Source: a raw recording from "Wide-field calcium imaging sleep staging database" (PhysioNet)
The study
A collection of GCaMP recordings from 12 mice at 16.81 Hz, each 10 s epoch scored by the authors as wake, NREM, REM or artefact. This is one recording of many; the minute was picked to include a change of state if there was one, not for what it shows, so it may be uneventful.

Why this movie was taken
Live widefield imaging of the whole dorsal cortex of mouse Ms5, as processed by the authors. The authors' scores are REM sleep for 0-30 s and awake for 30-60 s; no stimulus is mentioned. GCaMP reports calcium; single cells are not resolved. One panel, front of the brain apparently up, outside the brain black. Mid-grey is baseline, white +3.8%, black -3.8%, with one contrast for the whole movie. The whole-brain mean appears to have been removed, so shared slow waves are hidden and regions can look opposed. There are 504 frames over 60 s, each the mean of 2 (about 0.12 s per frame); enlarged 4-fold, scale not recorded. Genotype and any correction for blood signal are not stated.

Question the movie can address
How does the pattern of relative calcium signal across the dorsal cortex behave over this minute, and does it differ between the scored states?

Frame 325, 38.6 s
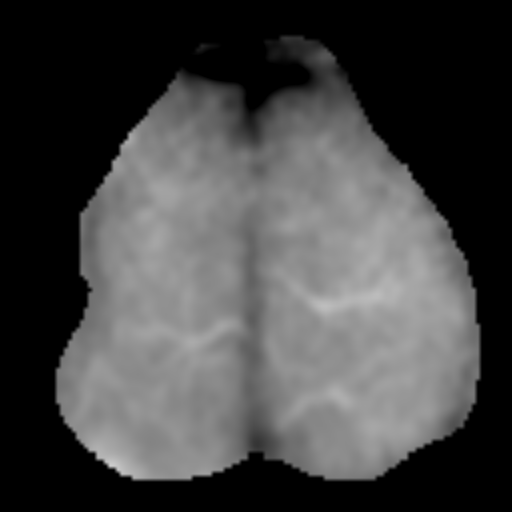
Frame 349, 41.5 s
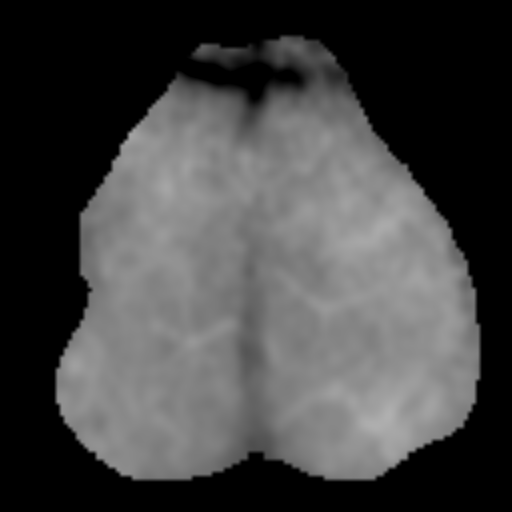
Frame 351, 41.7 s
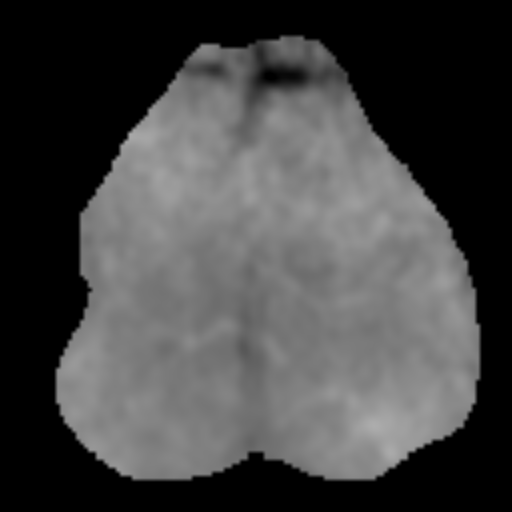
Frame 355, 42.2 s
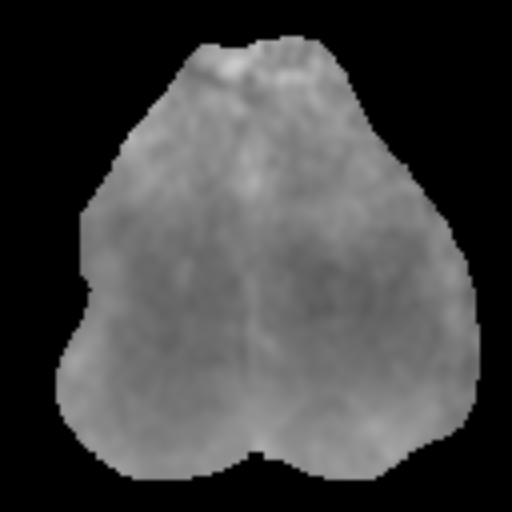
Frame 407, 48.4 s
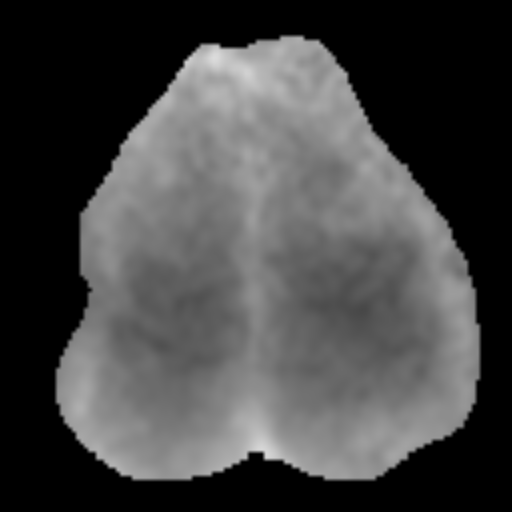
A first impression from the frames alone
Scored waking has two stages: the map flips sign within about one second, some 12 s after the REM/wake score boundary. Seen: from about 32 to 41.6 s the frontal band and midline are very low and the parietal lines bright. At 41.7 s the low has partly broken up, at 42.2 s frontal cortex is raised and somatosensory/parietal cortex is low on both sides, and by 42.7 s the midline is raised too. After this the large frontal-midline low does not return. The largest change of sign therefore falls inside one scored state, not at its border. Inference: stage one may be post-REM vasoconstriction in a still mouse and stage two a different waking substate, posture or movement regime. Alternatively the head or brain settled into a new position. The background gives no event at this time.

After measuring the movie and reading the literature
Brain map reverses once, twelve seconds into waking
In one awakening of one mouse, the brain-wide light pattern reversed within about a second some twelve seconds after waking was scored, along a pattern also seen in sleep and at waking; the cause, perhaps a shared swing in activity or blood, is untested, and the one other REM awakening did not show it.

What decides the cause could not be tested: the whole-brain mean has been removed, and there is no haemoglobin channel, EEG, EMG or video. The reversal itself is seen, once, in one of two REM awakenings.

In Ms5_fc11 the frontal pole rises from -3.1% (clipped, so a lower bound on the change) to +1.2%, while parietal cortex falls from about +0.5% to -0.85%, mostly between 41.4 and 42.4 s. This is about twice any other change of that length in the minute, 1.18% against 0.57%. It falls about 11.5-12.5 s after the scored border, inside scored waking. The frontal-most tenth of pixels holds 62% of the squared change.

The two stages are less separate than described. The reversal runs along an axis also used at wake onset (r = -0.93), in a small REM dip (0.94) and later in waking (0.94), and this holds without the frontal pole, midline and edges (0.85-0.90 in size). Stage one nearly collapses at 35-36 s, and stage two returns towards zero twice. All regions reach half-change within about one frame.

I infer that a signal shared by the whole brain rose and then fell, about 55% likely. Removing the mean would turn a fall into the mirror image of a rise, so the processing could have produced the opposed regions, though not a change from nothing. Averaging two frames cannot, and the chosen excerpt has no jump at 40 s. A vascular share is likely: vessel lines account for 40-54% of the fine-scale change with independent templates. Against a simple mirror, fine-scale maps match only moderately (0.44-0.72), and vessels follow parietal cortex at only 0.62.

Movement is not excluded. Sideways displacement explains 0.1% of the fine-scale change, and a 0.3-pixel shift would probably have shown, but a 0.1-pixel shift might not. Tilt and focus are untested, and frame differences peak around the event.

The other REM awakening, Ms7_fc4, speaks against a general sequence: its fast change near 41 s runs in the opposite direction (r = -0.37). Three other Ms5 movies reach at most 39% of this change, but none holds a REM awakening. Ms5_fc2 shows a fast waking reversal on another axis.

The nearest paper opened, PMC7758068, reports arterioles constricting within seconds of waking from REM. What remains as new is one delayed reversal, in one mouse, with its cause untested. The record does not mention it and the dataset's paper was not found.

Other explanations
1. Head or brain movement (15%).
- For: frame-difference peaks at 41.5, 41.9 and 42.7-43.0 s; the frontal pole, which dominates the change, could not be tested.
- Against: sideways displacement explains R2 0.001 of the fine-scale change. With independent templates, a 0.3-pixel shift injected on top of the flip gives 0.19-0.29, but a 0.1-pixel shift only 0.02-0.05, so shifts of about 0.1 pixel are poorly tested. The baseline was modelled, since no raw image exists. The midline change is a single peak, not a light-dark pair, and the change is symmetric and spread over about 8 frames. Tilt, focus and pressure on the window are untested.

2. A real second waking substate with redistributed calcium (15%).
- For: broad symmetric parietal fall, lasting change of level, vessel and parietal signals partly separate.
- Against: same axis already present in REM; most of the power is at the frontal pole; 0 of 1 other awakening.

3. The reader's stage one as post-REM vasoconstriction in a still mouse: one possible half of the best explanation. Vasoconstriction fits published timing but no haemoglobin channel exists; stillness is unsupported, as frame differences also peak at 35.7-35.8 s.

4. Splice, display or filter artefact (5%). Against: fixed contrast, no jump at 40 s, gradual change. The authors' filters are not stated.

5. Late or coarse scoring, with the true awakening at about 41 s (10%). Against: the first large departure starts at about 31.5 s. Cannot be settled without EEG/EMG.

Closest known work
Nearest: PMC7758068 (opened, passages): upon waking from REM in head-fixed mice, arterioles constrict back to baseline within a few seconds. The caption of its Figure 4D names the REM-to-awake transition, and the text cites Figure 4G for the constriction. Same: fast large vascular change on waking from REM. Differs: event averages, small windows, blood measured directly. Left as new: a single later reversal about 12 s into waking, in mean-removed whole-cortex data, seen once.

PMC12119086 (opened, passages): vessel-related changes in GFP fluorescence at locomotion onset; the sagittal sinus is suspected of behaving differently from local vessels. Not sleep.

PMC5648115 (opened, passages): laboratory method; no REM-to-wake transition in the passages read.

PMC9653484 (opened, passages): widefield calcium in mouse sleep with global signal removal; no delayed waking reversal in the passages read.

PMC6299136 (opened, passages): brain-wide blood-flow surges in REM in rats, by ultrasound.

PMC11209646 (not opened, abstract only): arousal is related to global voltage and blood signals in awake mice.

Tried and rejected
- My first vessel test was partly circular: its template included pre-flip frames, giving R2 0.70 and r = 0.90. Independent templates give R2 0.40-0.54, and r = 0.62 with parietal signal.
- My first displacement control was too easy: a 0.1-pixel shift gave R2 0.52 alone but 0.02-0.05 on top of the flip with independent templates. Shifts of about 0.3 pixel are disfavoured; smaller ones are not excluded.
- PC1 over the whole minute is helped by the flip itself; leaving out 40-43 s still gives 79%.
- Frontal-to-midline order: not supported.
- Splice at 40 s: none seen.
- A 41 s event shared with Ms7: opposite direction, r = -0.37, treated as coincidence.
- Fast reversal as special to awakening: Ms5_fc2 has one in waking on another axis.

